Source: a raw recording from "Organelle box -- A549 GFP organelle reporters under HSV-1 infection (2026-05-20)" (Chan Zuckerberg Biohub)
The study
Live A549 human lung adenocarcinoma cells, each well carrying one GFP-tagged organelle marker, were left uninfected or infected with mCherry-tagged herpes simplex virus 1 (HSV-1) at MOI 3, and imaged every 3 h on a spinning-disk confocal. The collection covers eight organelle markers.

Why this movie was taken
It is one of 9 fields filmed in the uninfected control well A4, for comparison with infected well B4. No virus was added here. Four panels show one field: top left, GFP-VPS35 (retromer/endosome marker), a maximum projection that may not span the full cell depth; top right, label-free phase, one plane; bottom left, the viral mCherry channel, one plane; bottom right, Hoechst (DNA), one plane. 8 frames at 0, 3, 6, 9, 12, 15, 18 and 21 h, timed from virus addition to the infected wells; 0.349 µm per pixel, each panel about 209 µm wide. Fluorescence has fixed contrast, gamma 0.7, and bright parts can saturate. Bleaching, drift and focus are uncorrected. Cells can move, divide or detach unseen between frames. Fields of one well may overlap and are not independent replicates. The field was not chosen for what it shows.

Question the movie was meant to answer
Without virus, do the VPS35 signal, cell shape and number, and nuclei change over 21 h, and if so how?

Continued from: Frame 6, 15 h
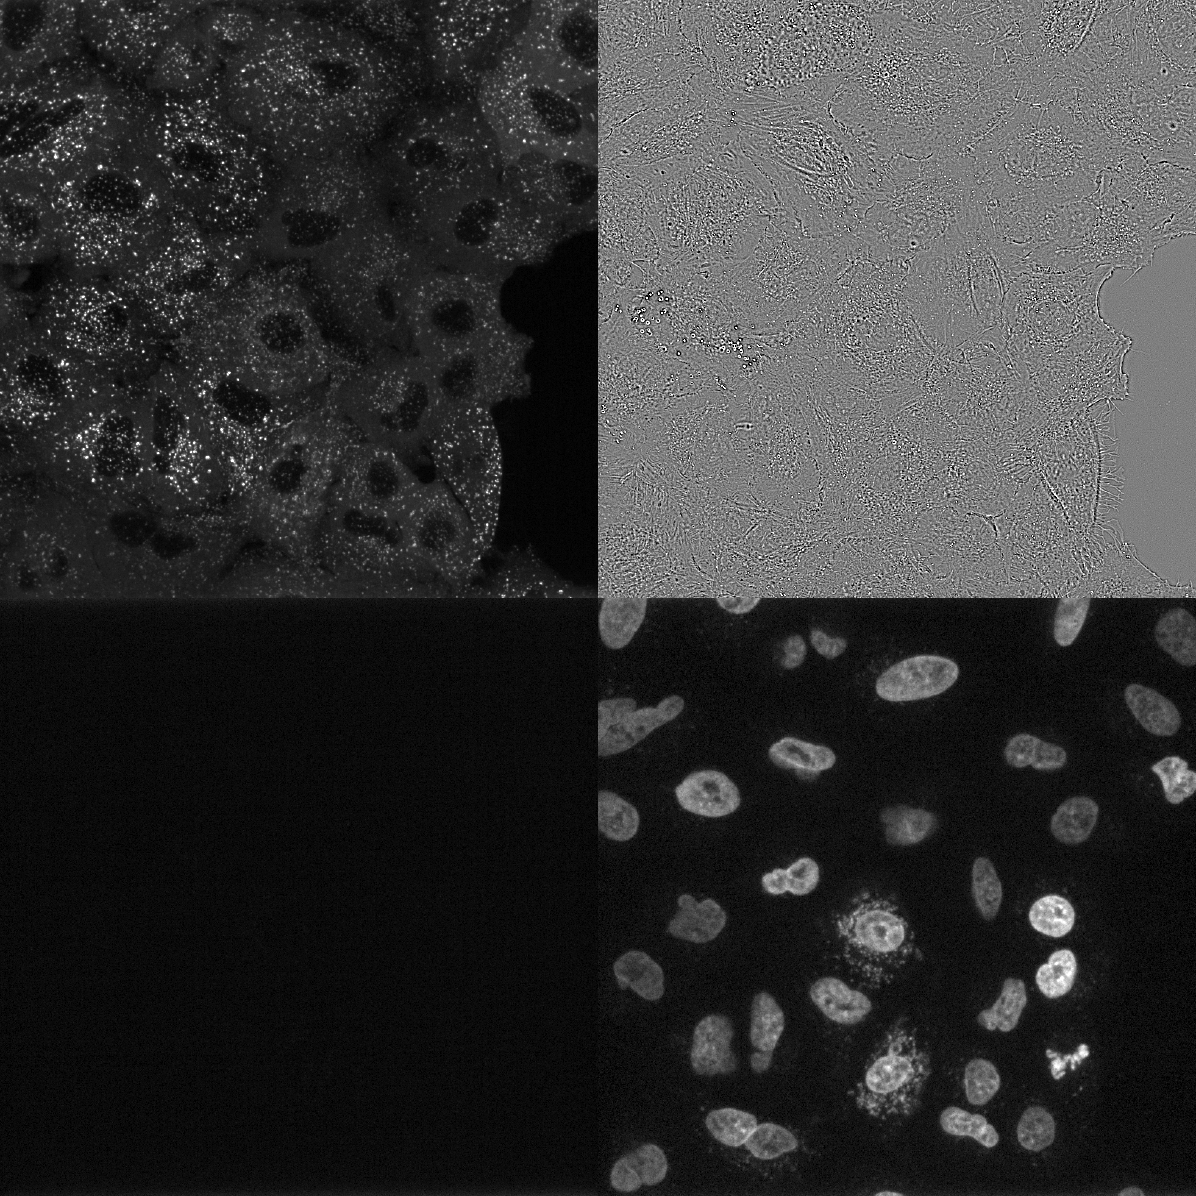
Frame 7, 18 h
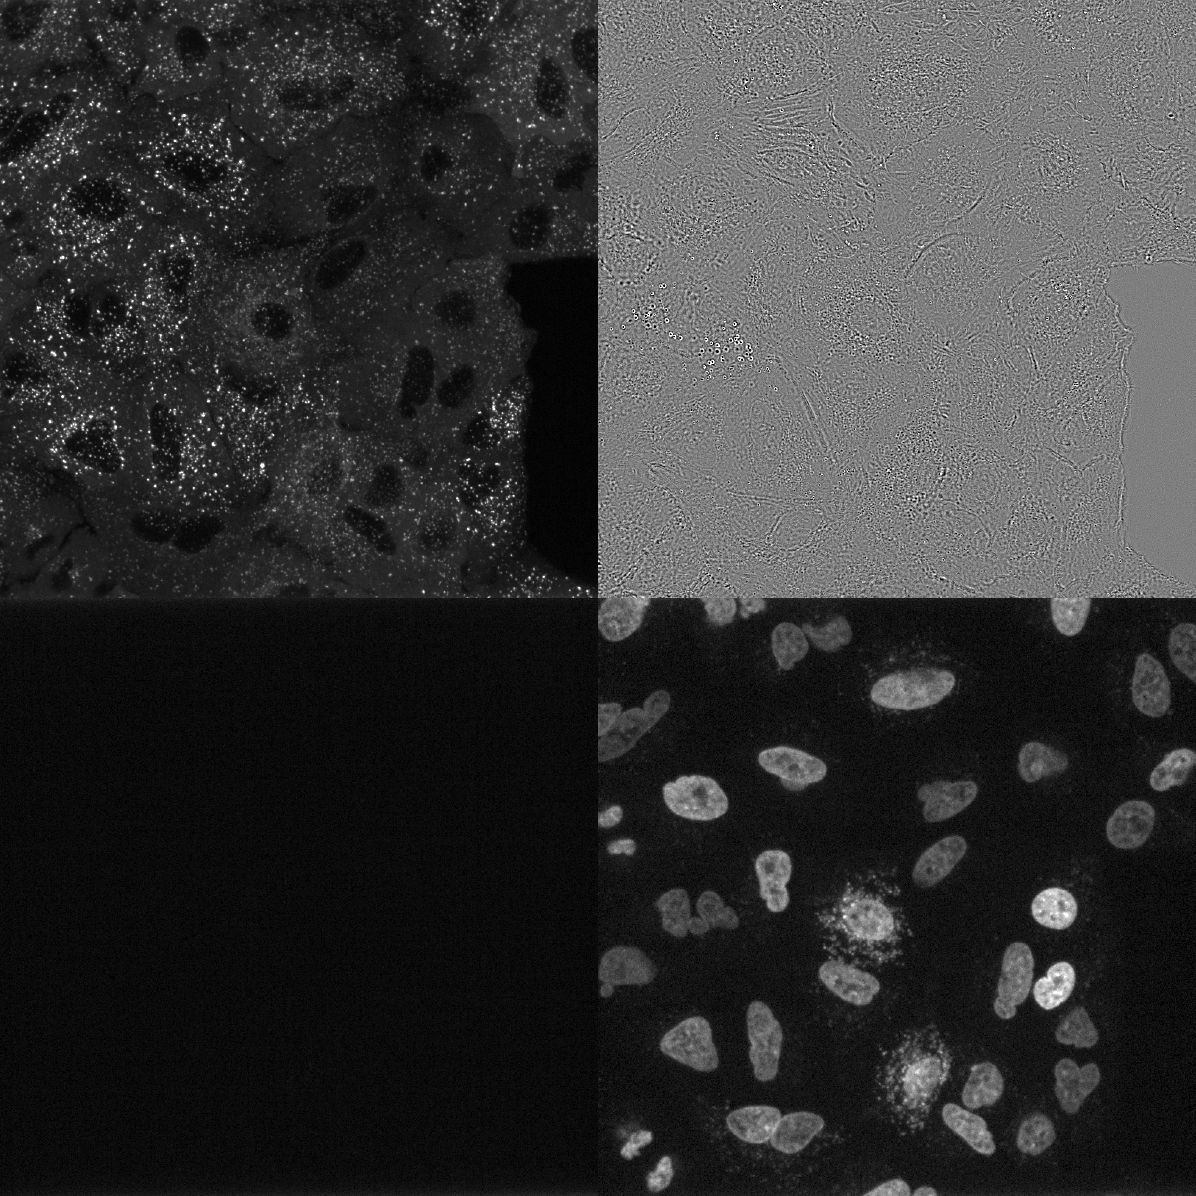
The border cell has finished dividing: its branching chromosomes have been replaced by two dim, decondensed nuclei, one triangular and one notched, each surrounded by bright VPS35 puncta. Both daughters therefore appear to have inherited retromer-bearing endosomes. The fringe of fibres is gone and a smooth margin has moved out about 9 µm, regaining the ground lost in mitosis and little more, so the cells have respread and adhered again within 3 h, probably by lamellipodial protrusion.

Two more divisions are likely at the opposite side of the field, where small, bright, compact pairs replace single nuclei, fitting telophase or early G1. The small pair near the top has enlarged, as expected of G1 nuclei importing protein and decondensing. The lobed nucleus beside the granular cells is now several bodies, which could be division or lobes coming into focus; phase has softened across the field, so the focal plane has probably shifted.

Hoechst specks persist around the same two nuclei. A fainter halo around a large oval nucleus, already detectable at 15 h, is stronger, perhaps from dye moving into organelles or from the new focal plane. VPS35 stays punctate overall and the viral channel dark.

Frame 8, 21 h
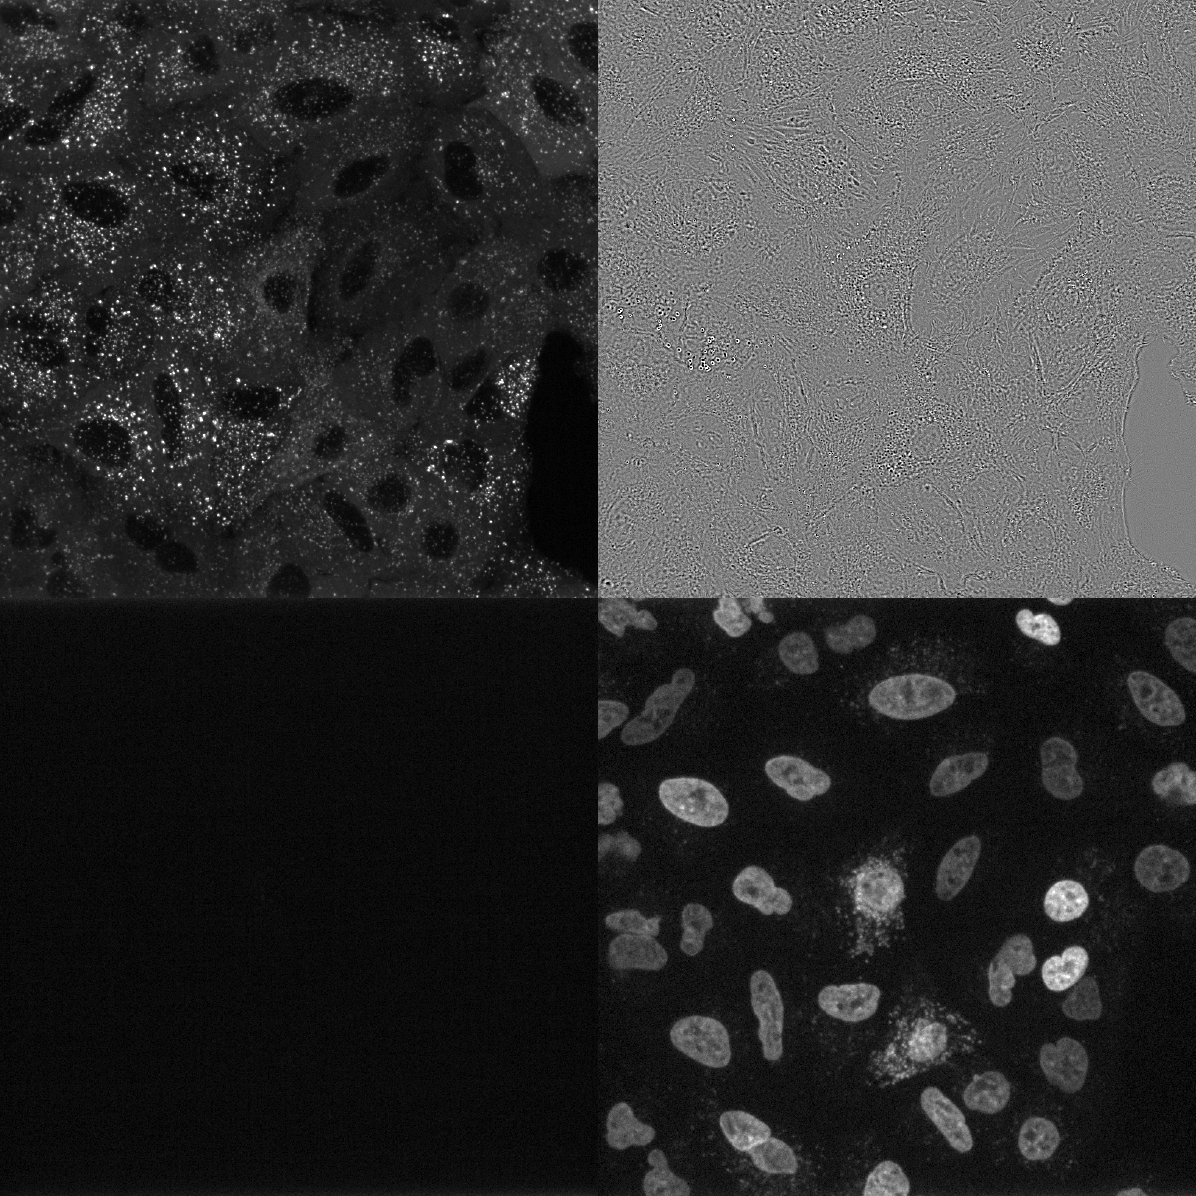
The sheet is still closing its last open space, now mainly by migration and spreading. Cells above the border space have advanced roughly 25 µm and a cell margin has entered from the far side, while the edge formed by the recent daughters barely moved. In the centre, one VPS35-poor cell has formed a broad, smooth lamella with a sharp margin; its dimmer haze probably reflects thinning or less overlap.

The bright compact pairs at the opposite side have nearly doubled in outline area and dimmed, strengthening the case for division. Near the top, a compact bright nucleus and another at the field edge replace one oval, probably a further division. Several triangular or notched nuclei have smoothed, while others remain waisted or lobed.

Hoechst specks have redistributed within their cells, again favouring cytoplasmic organelles. Over 21 h, uninfected cells divided, spread and reshaped their nuclei. VPS35 stayed punctate without a shared redistribution, but it drifted: the haze is about 17% lower than at 0 h and detectable puncta per cell-covered area about 10% fewer, which thinner cells or bleaching could explain. The viral channel stayed dark.

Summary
These A549 cells sort cargo through endosomes carrying VPS35-containing retromer while they divide, spread and migrate. At 0 h they formed an open sheet with cell-free space over about 32% of the field. By 6 h they had broadened into those gaps (19%). They closed nearly all the internal gaps by 15 h (8%), and by 21 h only part of the border space remained (4%).

Division was caught directly twice, as a metaphase plate at 12 h and as a condensed, branching chromosome figure in a border cell at 15 h. By 18 h that border cell had become two cells with decondensed nuclei, and its margin had regained the 7 µm or so lost in mitosis. Other divisions, such as that of the dumbbell-nucleus cell between 6 and 9 h, are inferred from paired nuclei. Several daughters had crinkled or notched nuclei that later smoothed, probably as their envelopes expanded in G1.

VPS35 stayed punctate over a cytosolic haze, and cells resembling the daughters of VPS35-rich parents also carried bright puncta. No clear cell death was seen, and the small granular cell of 0 h spread into the sheet by 6 h.

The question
Yes for cells and nuclei, and only modestly for VPS35. Without virus, cell shape and number clearly change: open space falls from 32% at 0 h to 12% at 12 h and 4% at 21 h, and visible nuclei rise from roughly 25 to just over 40, by division (12, 15 and 18 h) plus entry from outside the field. Nuclei change individually through mitosis, lobing, smoothing and flattening, without a shared end state. Hoechst signal dims broadly. One large oval nucleus that never divided lost about 60% of its signal at constant area, so bleaching, dye loss or focus must contribute, not only dilution by division.

VPS35 shows no common redistribution, but it drifts down. From 0 to 21 h the median haze falls about 17% and detectable puncta per cell-covered area about 10%, while puncta contrast hardly changes. Haze fell 24 to 28% in three other uninfected fields of this well, so the drift is not infection; cell thinning, bleaching and focus are not separable. The same measure fell about 60% for puncta in one infected field, so it can register a large loss. Three-hour gaps and one well limit generalisation, and softer focus at 18 and 21 h limits fine comparison.

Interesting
1. Two cells keep dense cytoplasmic Hoechst specks from 0 to 21 h and show no evident division. Much fainter specks surround several other nuclei, and around one large oval they strengthen from about 12 h, so the difference is one of degree. They could be dye in lysosomes, mitochondrial DNA or ingested DNA; general mycoplasma contamination is not excluded. I am fairly sure they are intracellular, but unsure what they are. LysoTracker, a mitochondrial nucleoid marker and a mycoplasma PCR would distinguish these.

2. Two nuclei in a VPS35-poor region stay touching or overlapping from 3 to 21 h, while other pairs separate. They may share one cell after failed cytokinesis, or be tightly packed sisters. My confidence is low without a visible boundary. A membrane label and imaging every few minutes would decide.

3. A neighbouring border pair has unusually bright nuclei from 0 to 21 h, and neither visibly divides. From 9 to 21 h the one measured throughout lost only about 10% of its total Hoechst signal, against over 20% for the undivided oval. They may be sisters sharing high dye retention or DNA content, perhaps delayed by the dye, which slows proliferation of other cultured cells in a dose-dependent way (PMC11468280). The persistence is clear, the cause speculative. FUCCI reporters, Hoechst dose series and ABCG2 inhibition would test this.

